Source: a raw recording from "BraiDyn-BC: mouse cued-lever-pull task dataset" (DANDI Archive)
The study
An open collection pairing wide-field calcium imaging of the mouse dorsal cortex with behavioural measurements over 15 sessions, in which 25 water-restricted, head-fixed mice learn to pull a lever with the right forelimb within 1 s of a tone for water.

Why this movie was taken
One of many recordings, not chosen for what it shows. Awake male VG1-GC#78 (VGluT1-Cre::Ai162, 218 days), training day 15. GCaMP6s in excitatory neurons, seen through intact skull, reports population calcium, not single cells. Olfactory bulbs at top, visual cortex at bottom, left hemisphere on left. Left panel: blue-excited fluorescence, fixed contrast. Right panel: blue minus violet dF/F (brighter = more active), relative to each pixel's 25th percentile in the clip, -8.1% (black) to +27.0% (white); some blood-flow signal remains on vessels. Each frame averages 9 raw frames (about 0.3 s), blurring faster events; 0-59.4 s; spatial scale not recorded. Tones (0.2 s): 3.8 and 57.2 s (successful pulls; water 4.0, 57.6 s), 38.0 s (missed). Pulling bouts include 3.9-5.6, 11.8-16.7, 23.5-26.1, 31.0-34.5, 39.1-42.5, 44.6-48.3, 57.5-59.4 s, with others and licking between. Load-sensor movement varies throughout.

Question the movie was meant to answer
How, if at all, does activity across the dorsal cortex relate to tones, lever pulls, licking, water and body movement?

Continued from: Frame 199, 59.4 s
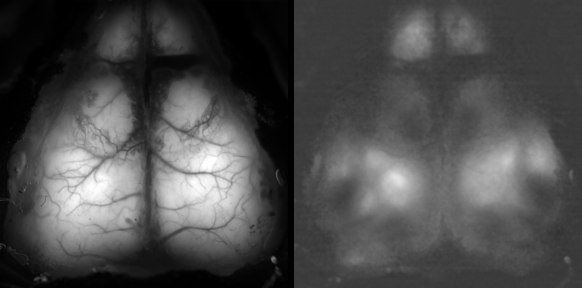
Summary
Excitatory neurons across the dorsal cortex alternated between a few largely mirror-symmetric activity patterns (left-right correlation 0.85–0.99), presumably through thalamic, callosal and motor-sensory connections.

- Limb-trunk pattern: Probable limb and trunk sensory cortex was active at 0.0 s and repeatedly sustained activity for seconds (about 9.3, 25.2, 34.2, 47.1, 54.0 and 59.1 s), often around quieter probable barrel cortex. It followed the load sensor (r about 0.8 in 2 s averages), so whole-body movement and posture probably drove it.
- Face pattern: Probable nose and mouth cortex, stronger on the right, rose within about a second of all 14 lick bouts.
- Frontal-whisker pattern: Posteromedial frontal and barrel cortex flared together briefly (faintly at 14.1 s; clearly at 21.9, 23.7, 35.7, 42.6, 55.2 and 56.7 s). All but 23.7 s came without lick contacts. Whisking is a good guess.
- Troughs: Sensory calcium fell below reference around 2.1, 3.3, 7.2, 15.6, 22.8, 30.3, 38.1, 41.7, 49.2 and 55.8 s, mostly when movement was low. The uncorrected fluorescence falls too, so reduced drive is likely and blood flow a minor part.

Frontal activity often preceded limb activity at pulls (3.6–4.5, 7.2–7.8, 23.4–25.2, 30.3–32.7 s). The olfactory bulbs followed a partly separate course.

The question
The movie answers largely, for movement. Limb cortex relates most closely to how much the body moves, in this clip (r 0.81–0.82) and in two day-7 clips of the same mouse, one of them resting (0.72–0.89). Licking adds a face-cortex response. Lever pulling as such explains little more: lever-down time adds nothing once movement is counted, and sensory troughs fall within listed bouts when the body is still (12–16 s) or moving about average (41–42 s). Around pull onset frontal signal peaks about 0.3 s after the onset frame and limb signal about 1 s after. Maps are mostly bilateral; only the last pull clearly favours left forelimb cortex, opposite the pulling paw.

No distinct auditory response appears. Anterolateral frontal cortex rose within about 0.6 s of all three tones, missed or not (5 to 9, 8 to 14 and 13 to 16%), but as part of rises already under way or repeated elsewhere without tones. Frontal activity preceded both a miss (37.2 s) and a success (57.0 s). Broad sensory activation after the missed trial shows that water is not required. Tone, pull and water fall too close together to separate, three trials are too few, and whisking and posture are not visible.

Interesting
1. Opposed sensory networks. At 42.6 s frontal, probable barrel and retrosplenial cortex are active around dark limb cortex; 25.5 s is nearly the reverse. The same map recurs in a resting clip of this mouse without tones, licks or water, so it is not a task or licking pattern. Whisking and body support may engage competing networks, or simply occur at different times; overall barrel and limb signals still rise and fall together. The contrast is clear, competition uncertain. Test with whisker and paw video, sensory mapping and silencing of either area.

2. Frontal activity in a still mouse. Anterolateral frontal patches rise at 12.9, 15.0, 30.3, 37.2 and 48.6 s while sensory cortex is suppressed or falling, all without lick contacts, several with body movement far below average. Unlike limb cortex, this territory is higher when the body is still (about 5 against 2%; r -0.51). Waiting or planning with the body still fits better than licking; small face movements remain possible. Confidence is good that they are neuronal, low on function. Align them with face video and silence them before tones.

3. Partly independent bulbs. The bulbs are bright at 0.0 and 25.5 s but low at 42.6 s during a cortical flare, and sometimes differ from each other. They tend to follow limb cortex by about 0.6 s (r 0.5–0.6), so they share a slower movement or breathing influence. The signal is barely changed by blood-flow correction, which makes a vascular cause less likely; sniffing or uneven airflow remains a guess. Record breathing and block one nostril.

